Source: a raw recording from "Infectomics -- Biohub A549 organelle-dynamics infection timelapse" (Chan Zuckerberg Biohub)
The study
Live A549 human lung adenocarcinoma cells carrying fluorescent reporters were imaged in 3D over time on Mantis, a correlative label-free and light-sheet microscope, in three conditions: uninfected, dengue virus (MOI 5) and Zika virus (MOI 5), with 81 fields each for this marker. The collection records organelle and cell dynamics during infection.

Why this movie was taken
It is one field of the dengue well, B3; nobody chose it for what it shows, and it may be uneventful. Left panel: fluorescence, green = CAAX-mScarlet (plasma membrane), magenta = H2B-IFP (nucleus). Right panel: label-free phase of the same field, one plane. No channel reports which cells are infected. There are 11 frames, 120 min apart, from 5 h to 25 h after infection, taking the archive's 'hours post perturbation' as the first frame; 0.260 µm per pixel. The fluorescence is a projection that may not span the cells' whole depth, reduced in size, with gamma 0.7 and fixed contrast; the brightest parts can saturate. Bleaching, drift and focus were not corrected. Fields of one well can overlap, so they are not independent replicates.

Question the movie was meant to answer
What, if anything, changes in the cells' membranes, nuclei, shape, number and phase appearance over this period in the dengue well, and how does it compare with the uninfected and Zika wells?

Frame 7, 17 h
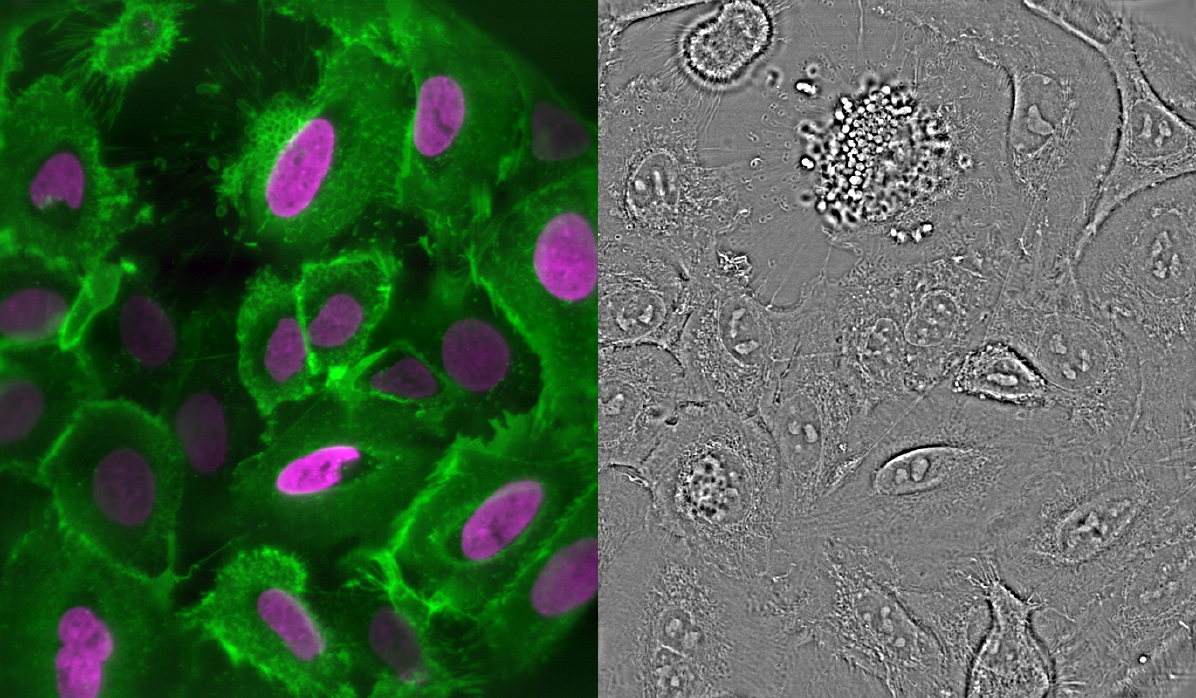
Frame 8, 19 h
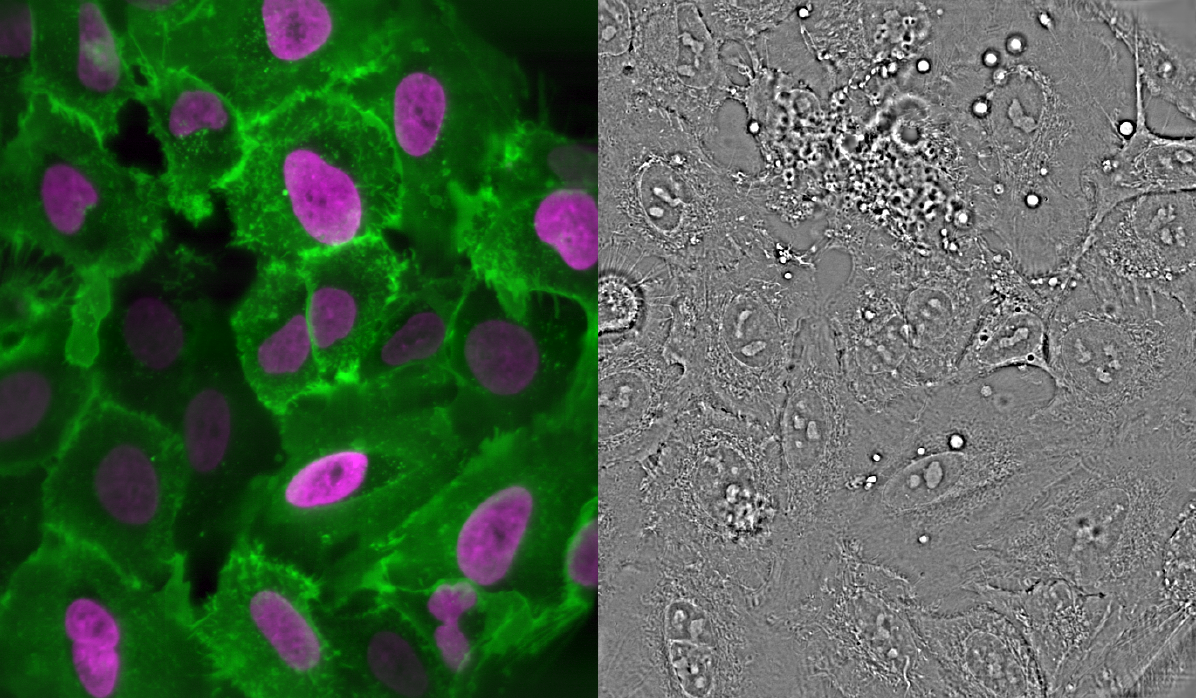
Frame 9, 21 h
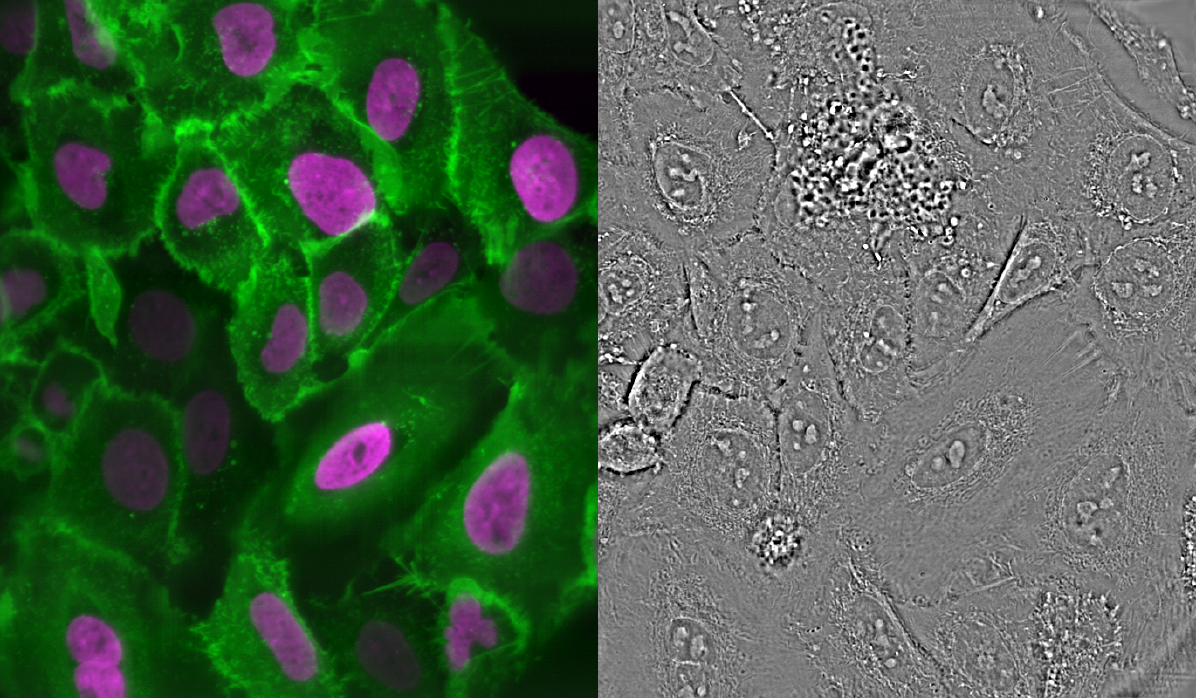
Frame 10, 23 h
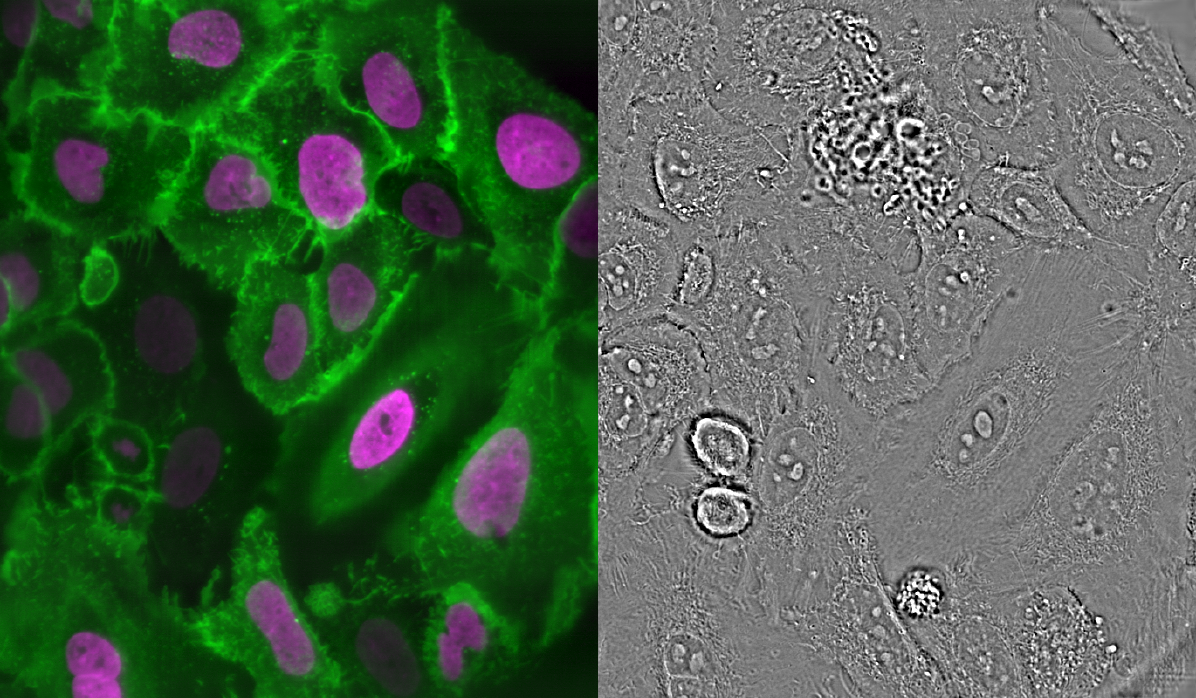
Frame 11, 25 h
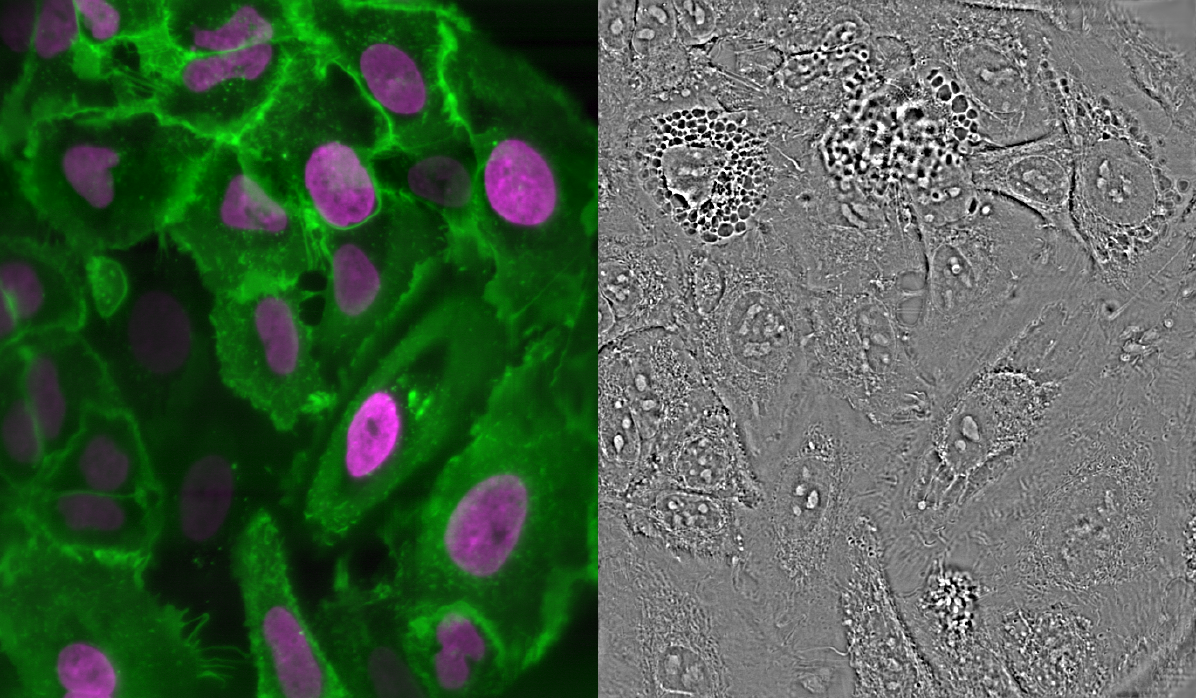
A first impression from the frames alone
Foamy perinuclear vacuolation appears within about 2 h in several cells, mostly without a CAAX outline and with intact nuclei. Frames: the upper-left cell is only finely granular at 23 h, and by 25 h tightly packed vacuoles, mostly 2-3 µm across, surround its nucleus. At least two other cells hold vacuoles by then. CAAX-mScarlet does not outline most of them, and the H2B nuclei stay whole. Known: flaviviruses remodel the ER, and Zika causes ER-linked vacuolation in some human cells. Inference: near-simultaneous onset in a minority of cells suggests a threshold event such as ER swelling, endosome swelling or lipid storage. A live cell that vacuolates while keeping an open nucleus would fit a paraptosis-like route better than apoptosis. The cause is not shown, because infected cells are unmarked. The notes found no such foam in three uninfected fields.

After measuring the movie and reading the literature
Sudden foaming of a few dengue-well cells
About a day after dengue virus was added, about seven cells or cell patches in two of three fields filled with dark, probably watery bubbles within two hours, and the one such cell that could be followed looked mostly normal again two hours later.

What could not be tested comes first. Nothing marks infected cells, organelles or death, there is one well per condition, and filming stops at 25 h. Cause, compartment and fate are therefore inference.

The foam itself is seen. At 23 h the upper-left cell with the notched nucleus has fine granular cytoplasm; at 25 h a honeycomb of phase-dark compartments packs its perinuclear zone. Enclosed lumens go from 3-9 to 71; a patch at the debris edge goes from 4 to 13 and the right neighbour from 5 to 22. The last two are partial. CAAX draws no visible rings. The right neighbour's nucleus is steady; the upper-left one shrank from 178 to 142 µm² over six hours without condensing.

It recurs in dengue field 002000, in two cells at 23 h and two others at 25 h, making about seven cells or patches in two of three dengue fields. Field 003006 shows none, nor do two uninfected fields. The Zika field instead has large dark spaces hugging nuclei from 21 h.

Local density supports this: 60 and 58 lumens per 29-µm window against an uninfected maximum of 28. Other measures do not. Whole-field totals at 25 h are alike (260 and 269; uninfected 250 and 281), the giant cell or debris reached 41 earlier in the main movie, and diameters do not change at onset. The final detector was tuned after the foam was seen.

The phase image is one plane, so foam outside that plane is missed, but neighbours in the same frame stay sharp and granular, so focus or reconstruction is unlikely to have made it. The fluorescence projection could hide weak CAAX rings.

Dark lumens suggest watery content and argue against lipid. Since foam replaces a fine filamentous network, I favour ER or mitochondrial swelling, with endolysosomes a real rival.

The paraptosis-like reading is not excluded but is weakened. The one foamy cell that could be followed went 16, 95, 30 lumens at 21, 23, 25 h and its visible cytoplasm is granular again. That is one of one, partly out of frame, and 30 is still above its baseline. No foamy cell was watched to die. Onset in only the last two frames of both positive fields also fits a timed, non-viral well event.

The record does not mention vacuoles. Zika-induced ER vacuolation and death (PMC6971992) and dengue-linked vacuolation of blood monocytes (PMC8121593) are known. What remains new is rapid foam in A549 cells of a dengue well with one probable reversal. Imaging every 5-10 minutes with organelle labels and dengue antigen, in replicate wells, would decide it.

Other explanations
1. Paraptosis-like death as first proposed (15%): for, vacuoles with an open nucleus; against, 0 foamy cells were seen to die and the one followed looked mostly normal later. The cells foamy at 25 h have unknown fate, so it is not excluded. In 002000 a cell with a fragmented nucleus died by 25 h without visible foam at 23 h, so foam is not a required step.
2. Endosome, lysosome or macropinosome swelling (25% as compartment): dark lumens fit; absent CAAX rings are only mildly against. Debris uptake could contribute in the main movie; the lower-right foamy cells of 002000 adjoin no corpse.
3. Lipid storage (under 5%): droplets should be phase-bright. Sign can depend on focus, but nucleoli in the same plane are bright.
4. Non-viral stress of the well (medium, osmolarity, temperature, light; 35%): onset only in the last two frames of both positive fields fits a timed well event; a minority of cells is mildly against.
5. Focus or reconstruction artefact (under 3%): neighbours in the same frame are unaffected.
6. Same cells counted in overlapping fields: layouts look different, but registration was not run.

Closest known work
Nearest opened: PMC6971992 (review, vacuole passages), which describes Monel et al. 2017 (EMBO J, not opened): Zika causes extensive ER-derived vacuoles and paraptosis-like death by time-lapse and EM. Same: flavivirus, cytoplasmic vacuoles, live imaging. Differs: Zika, and vacuolation ends in death.
PMC8121593 (passages opened): dengue exposure of human whole blood vacuolates mononuclear cells, 82.5% against 24.1% at 24 h, linked to TNF-alpha. Same: dengue, 24 h. Differs: blood phagocytes, fixed stain.
PMC11581322 (opening only): BK polyomavirus, transient vacuolization of renal cells from 3 h at very high dose. Same: transient, a fraction of cells. Differs: virus and early timing.
PMC7508361 and PMC9555206 (openings only): Zika in myoblasts and neural progenitors.
Left as new: fine foam in A549 cells of a dengue well, its onset within 2 h, and one probable loss within 2 h.

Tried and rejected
Dark-object counting with clustering and Laplacian blob density scored granular cells and controls about as high as foam. Segmented diameters did not change with onset. Whole-field totals did not separate conditions. The left-edge foamy cell of 002000 at 23 h was not identifiable at 25 h and is not counted as recovery. The first reader's three uninfected fields were not all repeated: two were opened. An earlier draft called onset asynchronous; this is narrowed, because foam appears only in the last two frames of both positive fields.

